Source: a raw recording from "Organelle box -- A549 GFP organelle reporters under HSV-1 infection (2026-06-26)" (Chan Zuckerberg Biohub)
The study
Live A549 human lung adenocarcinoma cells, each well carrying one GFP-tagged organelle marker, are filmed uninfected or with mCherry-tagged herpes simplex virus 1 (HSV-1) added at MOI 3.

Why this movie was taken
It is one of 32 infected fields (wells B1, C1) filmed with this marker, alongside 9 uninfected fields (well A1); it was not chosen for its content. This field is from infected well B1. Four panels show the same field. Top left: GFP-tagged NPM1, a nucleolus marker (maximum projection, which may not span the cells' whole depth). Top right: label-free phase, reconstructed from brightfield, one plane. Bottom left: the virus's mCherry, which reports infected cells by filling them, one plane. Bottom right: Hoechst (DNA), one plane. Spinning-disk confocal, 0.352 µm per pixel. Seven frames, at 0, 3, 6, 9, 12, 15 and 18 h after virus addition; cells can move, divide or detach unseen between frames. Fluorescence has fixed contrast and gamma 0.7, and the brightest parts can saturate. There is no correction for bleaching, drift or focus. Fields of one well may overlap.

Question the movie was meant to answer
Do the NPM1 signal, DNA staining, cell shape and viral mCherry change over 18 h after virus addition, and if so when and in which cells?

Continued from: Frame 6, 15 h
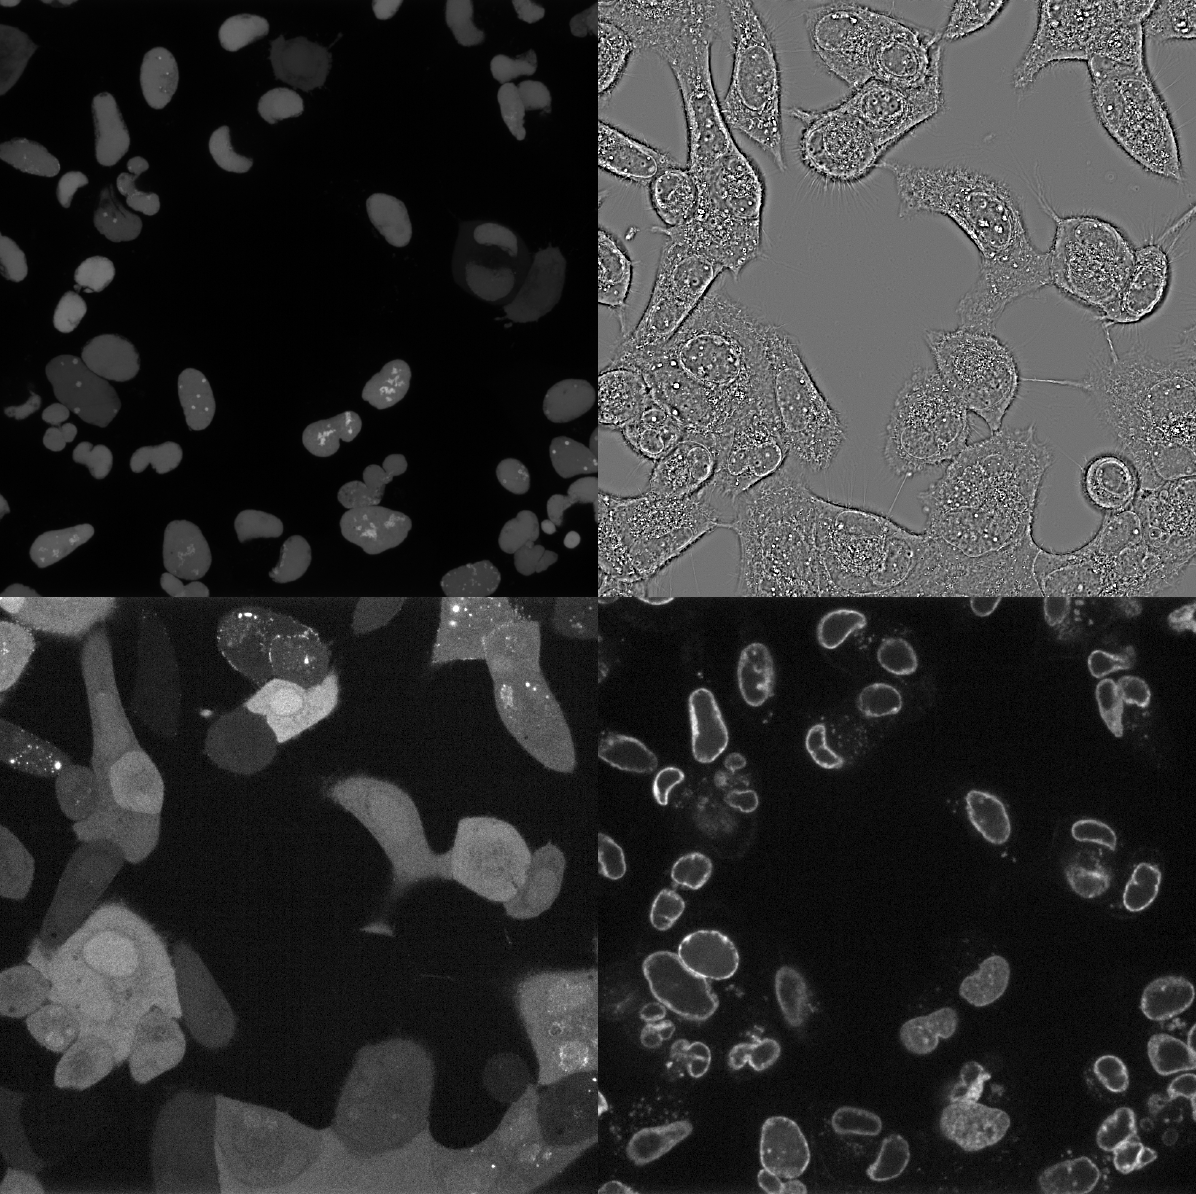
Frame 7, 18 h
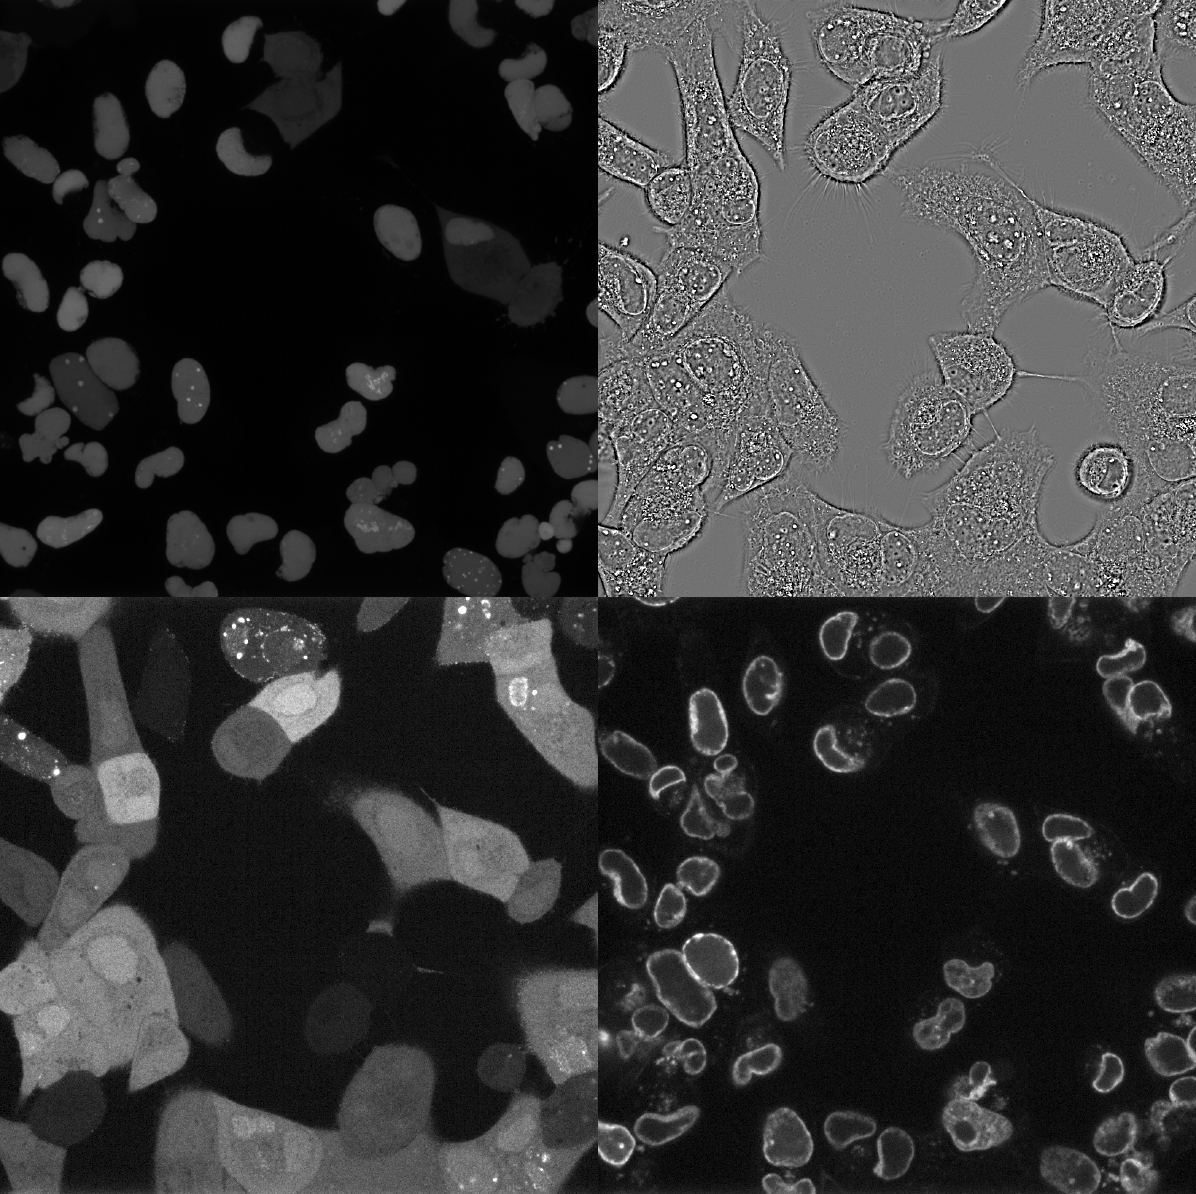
Infection is now reaching the holdouts. Of the two central nuclei, the lower has lost most bright NPM1 as its cell gained faint mCherry, so its infection was delayed rather than absent. Its upper neighbour has mCherry only just above background; its nucleus has become indented, with its nucleoli shrunk into one cluster. The reporter-positive cell below them finally shows weaker nucleoli and a round gap in its DNA, possibly a growing replication compartment.

NPM1 release is progressing. It now fills the brightest mCherry cell near the top, as bright in cytoplasm as in nucleus. In the binucleate cell at right it has nearly evened out between one nucleus and the cytoplasm, while its partner stays almost four times brighter. DNA rims persist in these nuclei, which argues against mitosis and suggests leakiness or altered transport rather than gross nuclear collapse.

Beside the polygonal cell, the outlines of several small infected cells have faded into continuous mCherry containing brighter nuclei. Other infected fields contain similar multinucleate masses, so virus-driven fusion is likely, though overlap in one plane remains possible.

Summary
HSV-1 takes over the nucleus, and in these A549 cells nucleoli, chromatin and finally nuclear containment changed as infection progressed. At 0 h many nuclei held compact, NPM1-rich nucleoli, though some already had mostly diffuse NPM1. By 3 h many nucleoli were fragmenting, before any mCherry, while uninfected fields kept theirs compact. At 6 h viral mCherry faintly filled a few cells; DNA lined the rim of several hollow nuclei, probably displaced by expanding replication compartments, and many cells had retracted. About fourteen cells were positive by 9 h and most by 12 h, while late responders lost nucleoli and gained DNA rims. From 15 h NPM1 entered the cytoplasm of a few mCherry-positive cells while their DNA rims persisted, suggesting leaky envelopes or altered transport. Some outlines merged, consistent with virus-driven fusion. Even the central holdouts were changing by 18 h, but most cells stayed attached. The staggered timing fits unequal viral dose, secondary spread, or differing cell states.

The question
All four change. NPM1 fragments from 3 h, becomes largely diffuse in most nuclei by 12–15 h, and reaches the cytoplasm of a few cells at 15–18 h. DNA rims are clear in about a fifth of nuclei at 6 h and in most by 12 h. Cells retract by 6 h; some later round or appear to merge. mCherry appears at 6 h and spreads through 18 h. Rims preceded mCherry in several cells, whereas a few positive cells kept nucleoli, so order varies. Three uninfected fields kept nucleoli and textured DNA for 18 h and closed their gaps; their GFP dimmed without nucleolar loss, so bleaching cannot explain the changes. They share one well, and a few of their cells also had faint nucleoli or GFP-filled cytoplasm. Three-hour gaps limit tracking.

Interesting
1. Diffuse NPM1 at the start does not seem to mark cells that express virus early. The tapered cell, and probably the hollow left nucleus, looked diffuse at 0 h, but among 100 nuclei linked from 0 to 6 h in this and two other infected fields, weaker starting nucleoli did not go with more mCherry or stronger DNA rims. Other work also found no pre-existing state preferred by HSV-1 among the markers it measured (PMC10374626). Confidence is moderate: few cells were positive by 6 h and links are automatic. Test: track every cell at short intervals with an immediate-early reporter.

2. Nuclei sharing a cell can lose NPM1 separately. In the right-hand binucleate cell at 18 h, one nucleus nearly matches the cytoplasm while its partner is almost four times brighter. This suggests local envelope or transport failure. Confidence is moderate, as overlap is possible. Test: image an inert nuclear reporter and lamin in 3D.

3. Small round NPM1 spots remain after lobed nucleoli vanish, for example in the elongated nuclei beside the polygonal cell at 15–18 h. They could be nucleolar remnants or new condensates. The spots are clear; their identity is not. Test: co-stain fibrillarin, UBF and viral ICP8, and label nascent rRNA.

